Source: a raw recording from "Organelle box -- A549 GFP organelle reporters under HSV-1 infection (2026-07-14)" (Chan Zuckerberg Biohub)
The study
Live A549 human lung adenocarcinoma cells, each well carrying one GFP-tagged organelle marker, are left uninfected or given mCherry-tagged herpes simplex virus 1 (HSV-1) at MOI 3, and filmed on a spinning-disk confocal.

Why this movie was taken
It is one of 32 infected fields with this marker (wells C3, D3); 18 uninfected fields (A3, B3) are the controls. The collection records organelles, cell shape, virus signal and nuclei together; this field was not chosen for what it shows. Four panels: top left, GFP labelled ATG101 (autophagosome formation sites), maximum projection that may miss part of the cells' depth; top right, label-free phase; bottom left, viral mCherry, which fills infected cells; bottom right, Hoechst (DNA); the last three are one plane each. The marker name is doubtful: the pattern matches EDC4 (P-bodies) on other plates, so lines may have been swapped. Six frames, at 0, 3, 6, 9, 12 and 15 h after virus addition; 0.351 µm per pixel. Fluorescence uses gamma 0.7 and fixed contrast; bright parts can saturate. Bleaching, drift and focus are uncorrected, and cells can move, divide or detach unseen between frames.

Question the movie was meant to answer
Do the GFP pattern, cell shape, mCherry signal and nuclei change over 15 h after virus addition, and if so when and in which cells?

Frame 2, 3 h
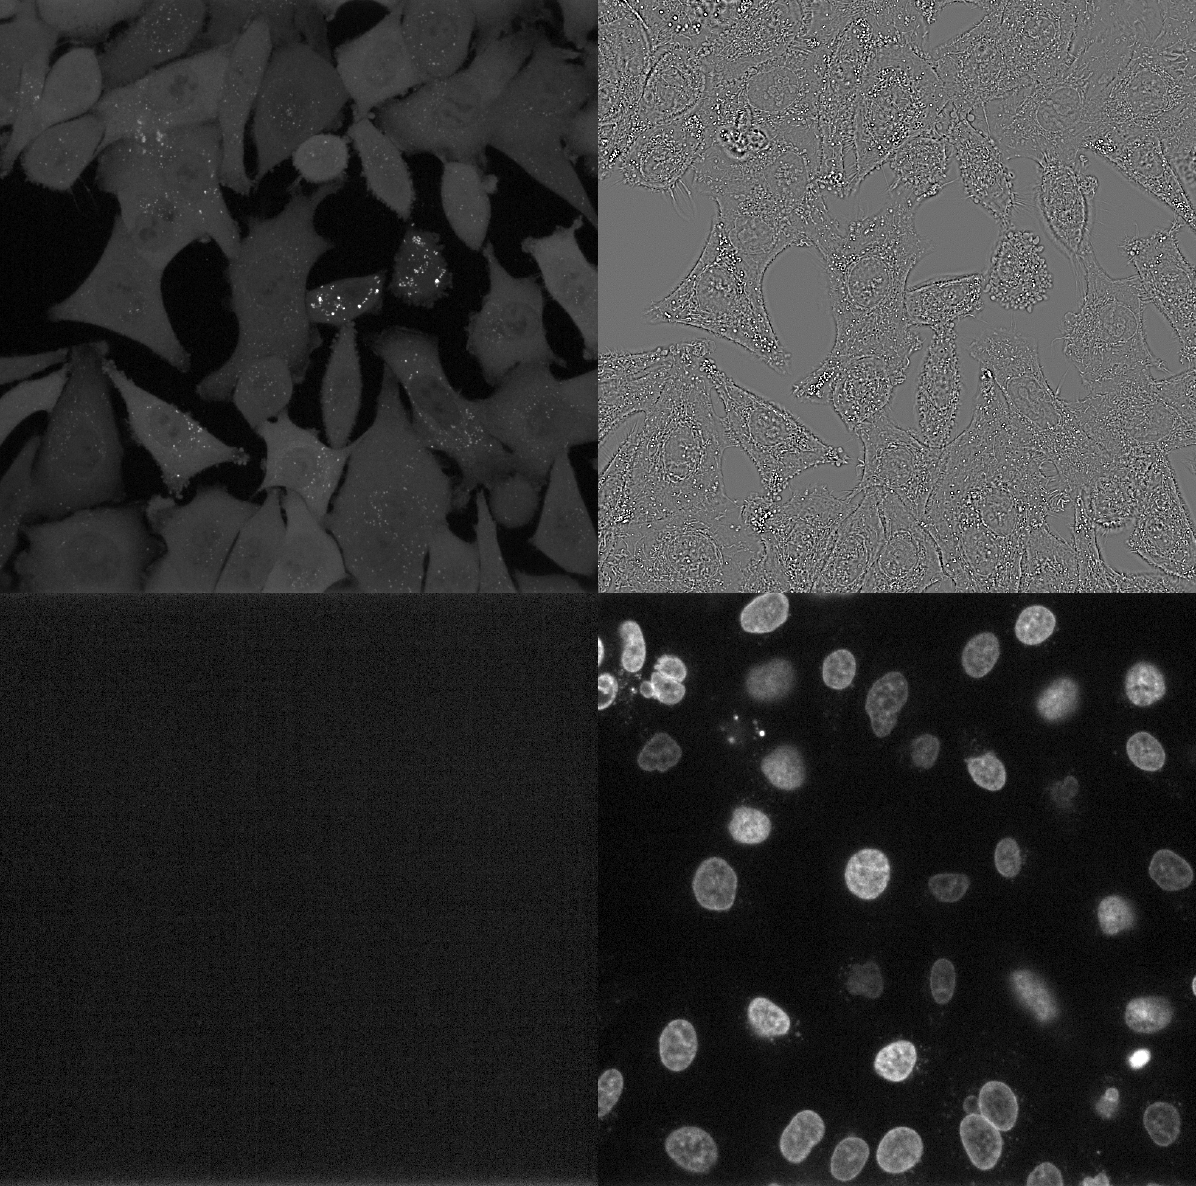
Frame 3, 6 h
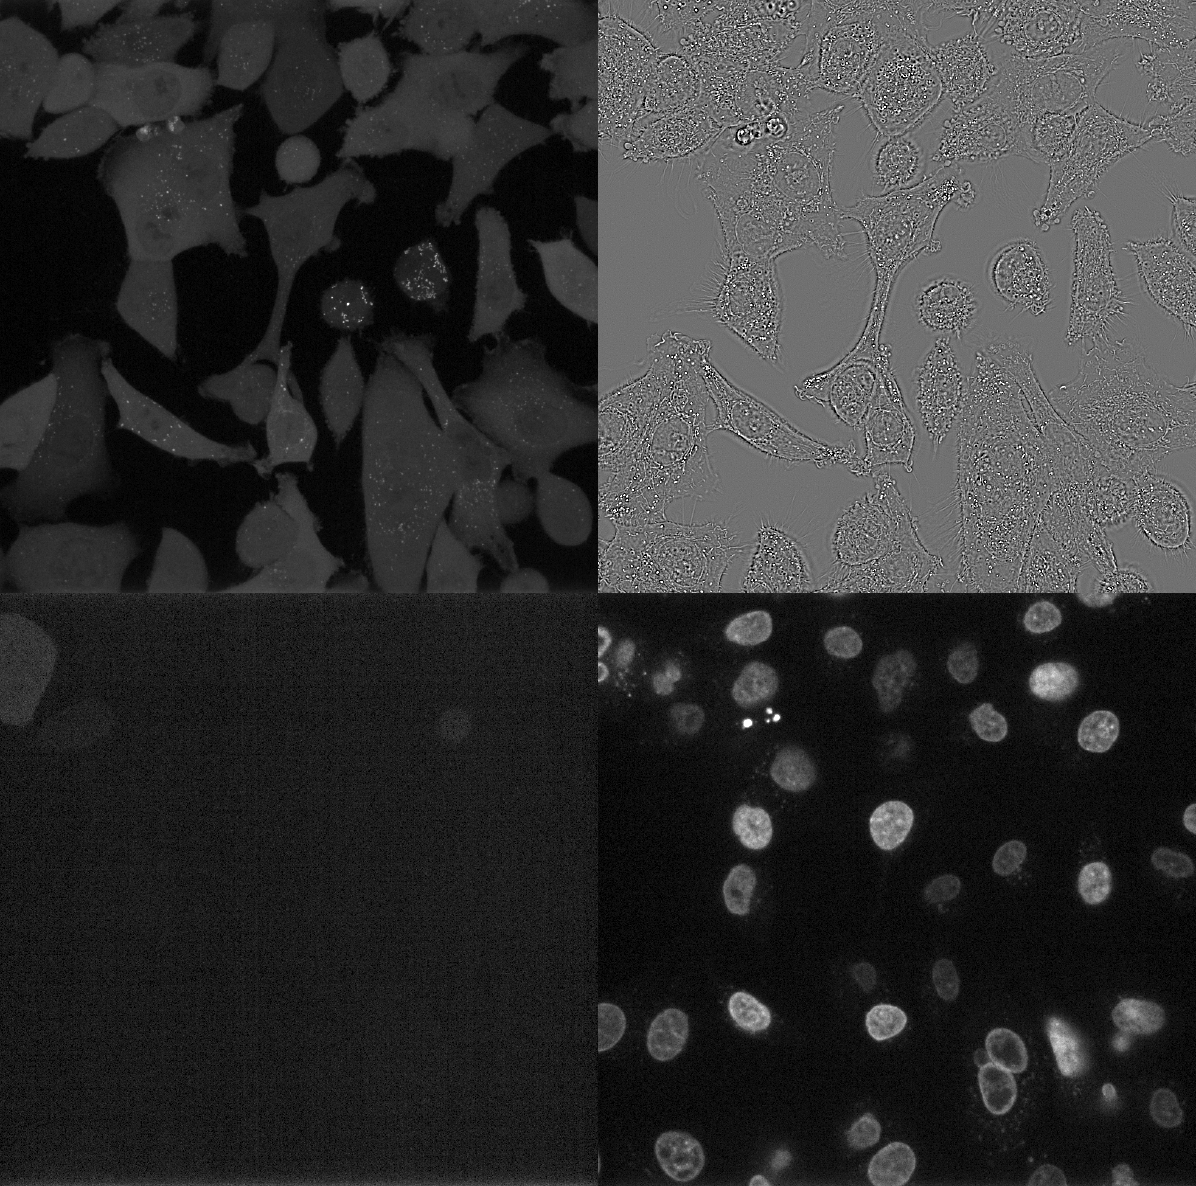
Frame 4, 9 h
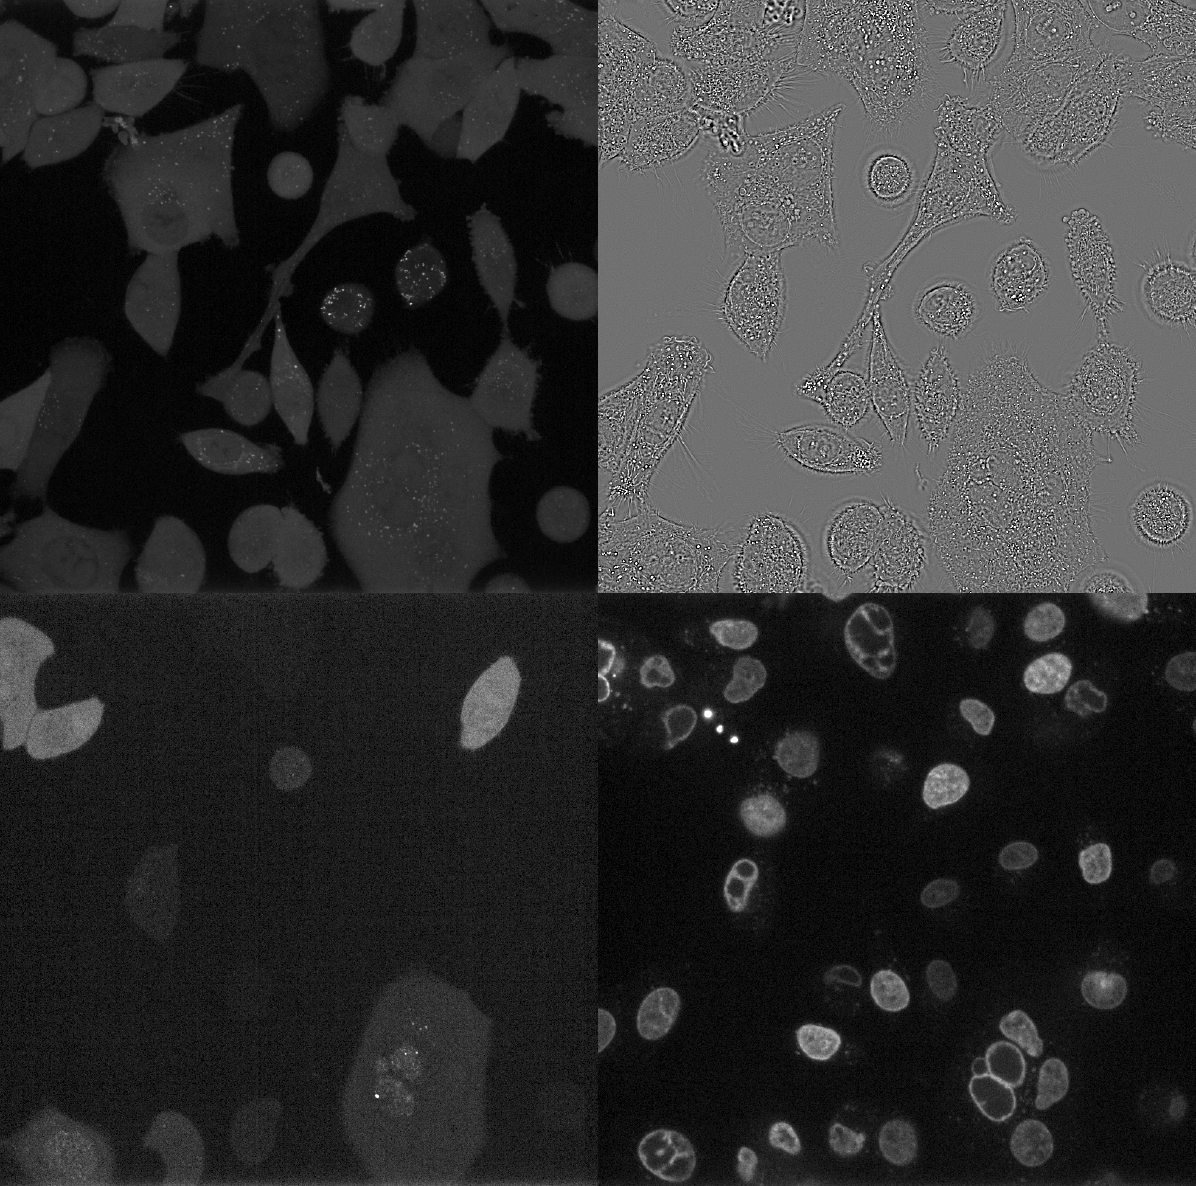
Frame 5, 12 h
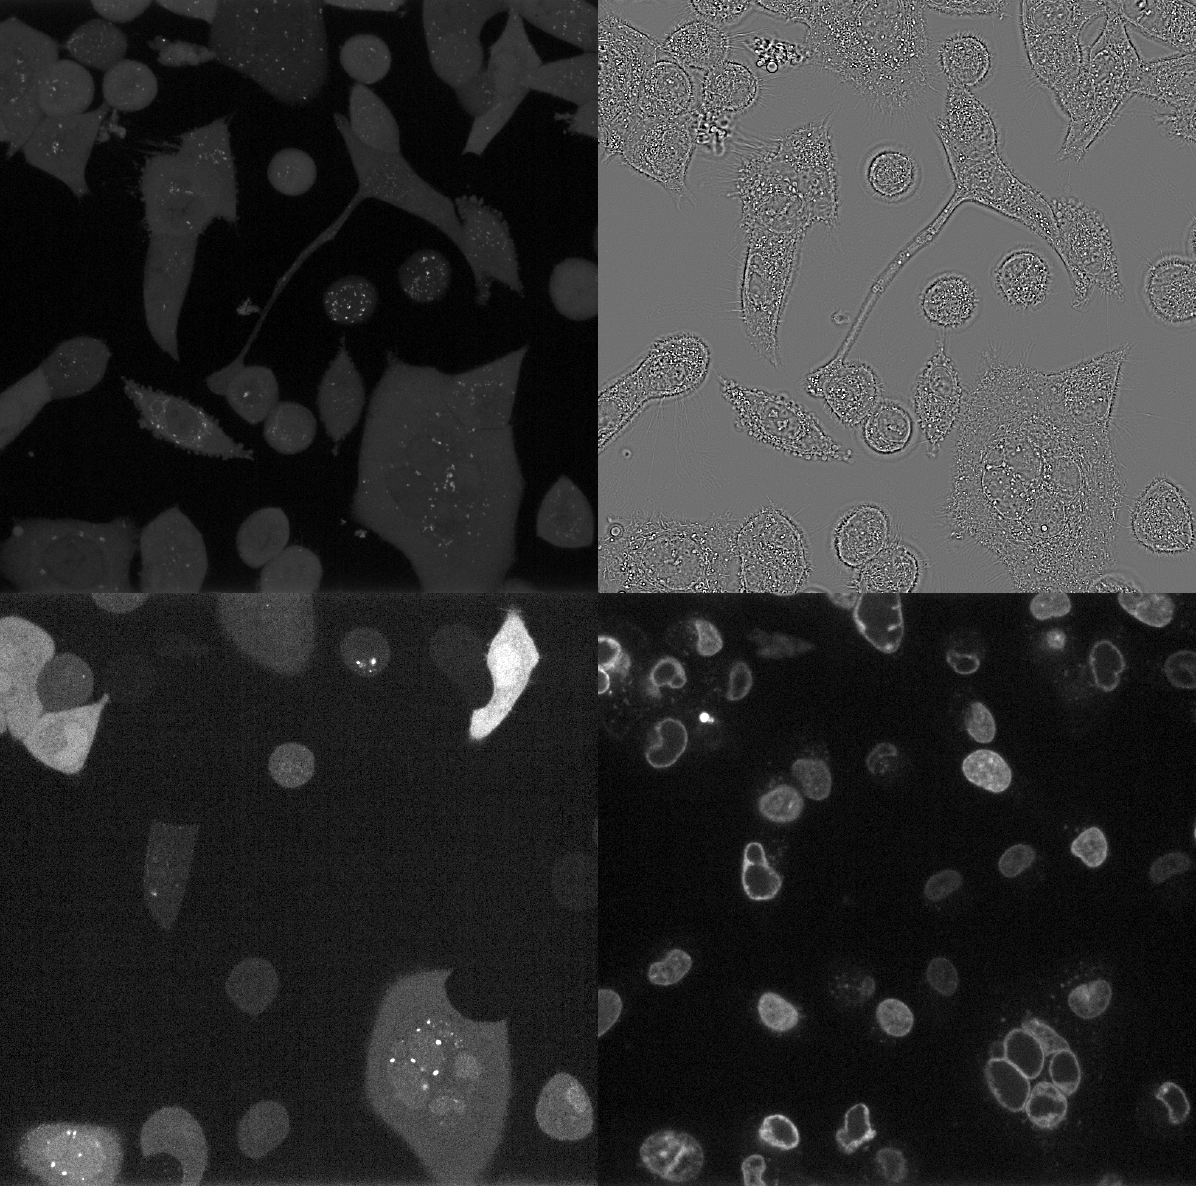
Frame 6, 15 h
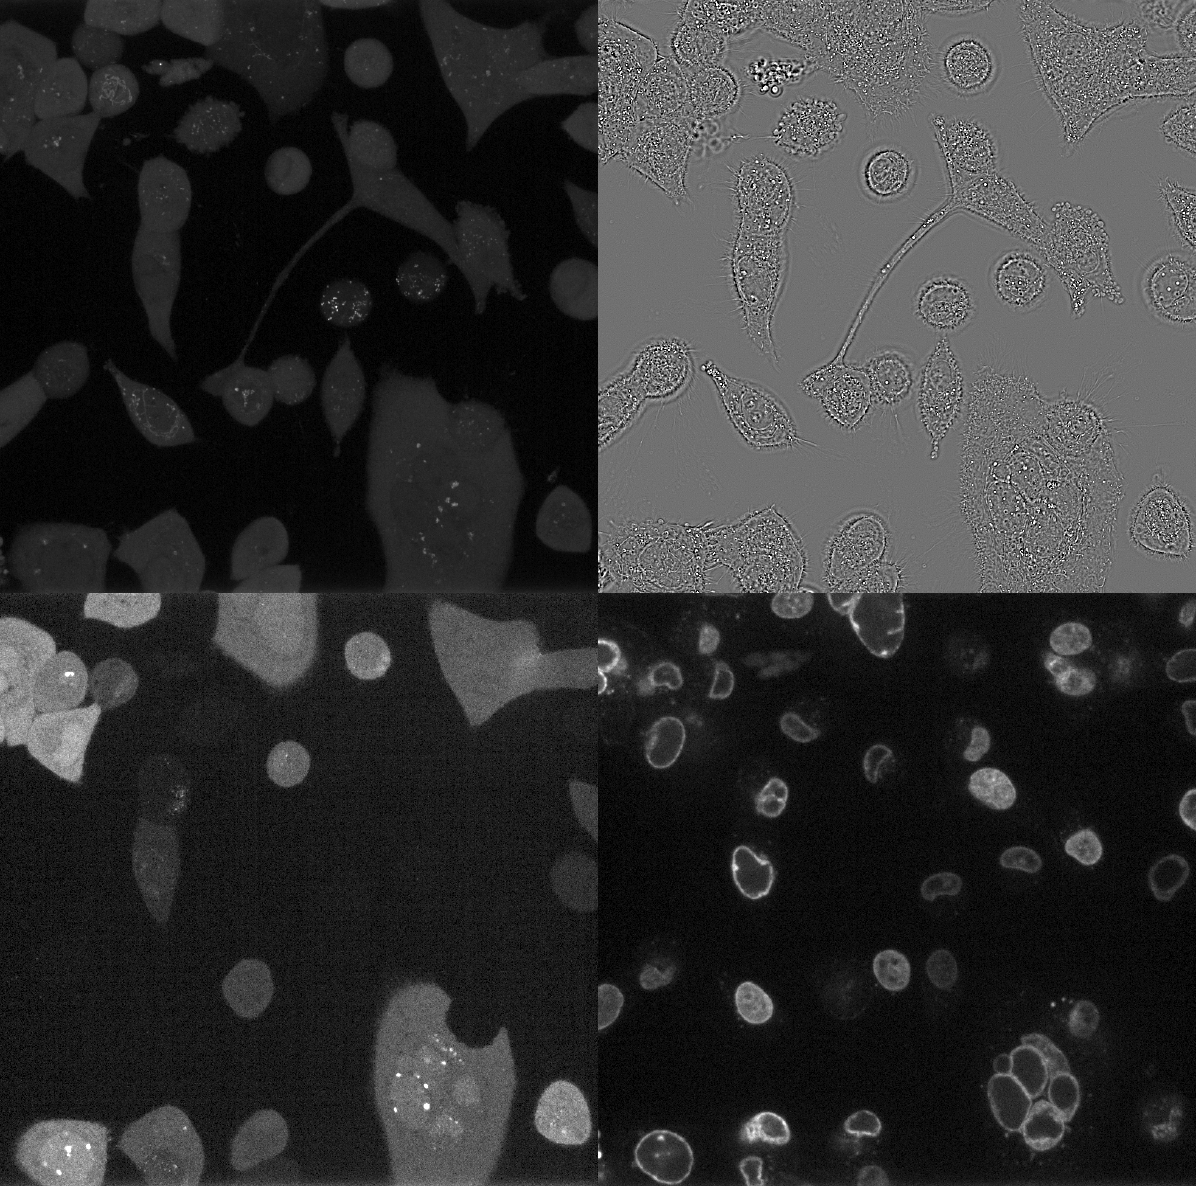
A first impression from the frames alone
A thread-like GFP network forms around intact nuclei as well as in a reporter-positive cell. Seen: the spindle cell changes from separate GFP puncta to a conspicuous perinuclear network by 12 h and keeps it at 15 h, without clear mCherry and with an intact nucleus. An mCherry-positive rounded cell has a coarse network at 15 h. Earlier comparison: another infected field shows such networks late, and none stood out in three uninfected fields. Inference: this may be a marker-bearing structure remodelled by exposure to virus before reporter onset. Neither typical P-bodies nor ATG101 initiation sites are expected to be continuous threads, so the doubtful marker identity makes it unexplained. Stress or protein aggregation is possible.

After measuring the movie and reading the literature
Green dots become brief threads after herpes exposure
In 10 cells from three herpes-treated fields, 12 to 18 hours after virus was added, a green protein normally spread out with small dots lit up a thread-like network, which was gone three hours later in four of the five cells that could be followed; none was scored in three untreated fields.

What cannot be tested here comes first: no organelle stain, no verified tag, no untagged infected cells and no viral stain in reporter-dark cells. Organelle, cause and infection state are therefore inference.

The tagged protein is normally diffuse with small dots. In the spindle-shaped cell the dots give way to faint strands at 9 h and a network hugging the nucleus at 12 and 15 h, while viral mCherry stays at background and chromatin looks normal. A rounded mCherry-positive cell at upper left gains a coiled network at 15 h, after its nucleus has hollowed. Both parts of the first reader's observation hold.

In shuffled crops from six fields I called 12 clear networks: 10 cells, all in the three infected fields at 12-18 h, against 0 of 78 control crops and 0 of 40 early infected crops. At 15 h that is 6 per 100 nuclei versus 0 per 123. Scoring was half blind, nine uncertain crops were all infected but two came at 3 h, and by field the contrast is only 3 of 3 against 0 of 3 (p = 0.10). Controls are denser and brighter; pasted-in networks were recovered in 62-100% of sites at scaled brightness but 17-88% at absolute brightness. The raw automatic score alone does not separate the groups.

The frames are maximum projections, which could merge stacked dots; the 12 h spindle network is partly beaded. Smooth arcs of 18-21 µm are hard to make that way, though overlap in depth could make separate threads look joined. Six or seven frames at 3 h spacing cannot show how threads form.

The inference of remodelling before reporter onset is only partly supported. Of 10 cells, three are reporter-dark, one borderline and six positive; at 15 h networks occur in 2 of 25 dark and 4 of 75 positive nuclei, no difference (p = 0.64). One cell turns positive 3 h later, but others gain networks after mCherry appears. The more telling fact is transience: of five cells with a later frame, four lose the network within 3 h and one keeps it. Focus measures argue against defocus in most, with some softening in one.

The shape suggests mitochondria. The nearest paper I opened, PMC9262197, shows long, branched mitochondria in HSV-1-infected cells, and ATG13, ATG101's partner, can surround mitochondrial fragments. Against this, phase gives no consistent match and a preprint reports smaller mitochondria and blocked mitophagy. Mitochondrial autofluorescence or Golgi and endosomal tubules remain open. I found no report in ten searches of ATG101 or EDC4 forming such networks. Deciding experiments: verify the tag, image untagged infected cells, co-stain TOM20, TGN46 and ICP4, and film every few minutes.

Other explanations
1. Golgi, trans-Golgi or endosomal tubules carrying the marker, about 20%. For: juxtanuclear arcs. Against: whole-cell mesh in one cell. Untested.
2. Green autofluorescence of mitochondria (flavin) rather than the tagged protein, about 20%. For: weak tag, diffuse GFP falls by about 40-45% over 15 h, and thread excess (4.9-10.9 units) does not clearly follow cytoplasm level (5.2-11.5); a short-lived metabolic change would also be transient. Against: unseen in controls at the same settings. Untested.
3. Filaments or aggregates of the tagged protein, about 10%. For: dots precede and follow threads. Against: organelle-like layout.
4. Stress, sparseness or secreted factors in treated wells rather than infection of that cell, about 10%. For: three cells are mCherry-dark with normal nuclei, and network frequency does not differ with reporter state. Against: sparse 0 h control cells show none. Late controls are denser, so not fully separated.
5. Crowded puncta merged by the maximum projection, about 5%. For: beading in the 12 h spindle cell. Against: smooth arcs of about 20 µm.

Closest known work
Nearest: PMC9262197 (passages read): HSV-1 at MOI 1-3 makes mitochondria elongated and branched, sometimes one network, by 9-16 h. Same: virus, time, thread-like shape. Differs: mitochondria imaged directly, other cells, no ATG101 or EDC4. Left as new: this GFP line lighting up such threads, briefly, in both reporter-positive and reporter-dark cells.
PMC11045090 (passages read): thin, elongated, perinuclear mitochondria at 8-12 h. Same and different as above.
PMC13585023 (passages read; preprint): perinuclear clustering but reduced fusion and loss of mitophagy adaptors; partly contradicts my reading.
PMC6739445 (passages read): ATG13 surrounds mitochondrial fragments after ivermectin. Differs: drug, fragments, second-scale waves.
PMC9876383 (passages read): a KSHV protein disassembles EDC4 P-bodies through autophagy. Differs: loss of dots, no threads.
PMC12187132, PMC9987799 and PMC11760598 seen only as search openings.

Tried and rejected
Automatic thread length per cell area alone: does not separate groups, because controls also score from crowded puncta, cell edges and two GFP-overbright cells. For example at 15 h it gives 328, 342 and 250 px per 1e5 cell px in infected fields versus 58 and 77 in two controls (the third was cut from the printout), but at 0 h 139-314 in infected and 177-373 in the same two controls.
Reporter bleed-through: rejected, the spindle cell has no mCherry.
Networks as a step before reporter onset: not general. One of 10 cells turns clearly positive 3 h after its network (25.5 to 85.7); the spindle stays dark; at least two (D3_7 at 160,273 and C3_9 cell 41) gain networks after mCherry appears.
Loss of network as a focus change: not supported. Cell-edge sharpness and Hoechst texture are similar before and after in the lost cells (for example 0.169 to 0.184 and 0.050 to 0.047), though edge sharpness falls in C3_9 cell 41 (0.295 to 0.226) and slightly in D3_7 cell 71 (0.369 to 0.345).
Phase match to identify the organelle: inconclusive.
A longer spike-in script printed nothing and was rerun smaller.

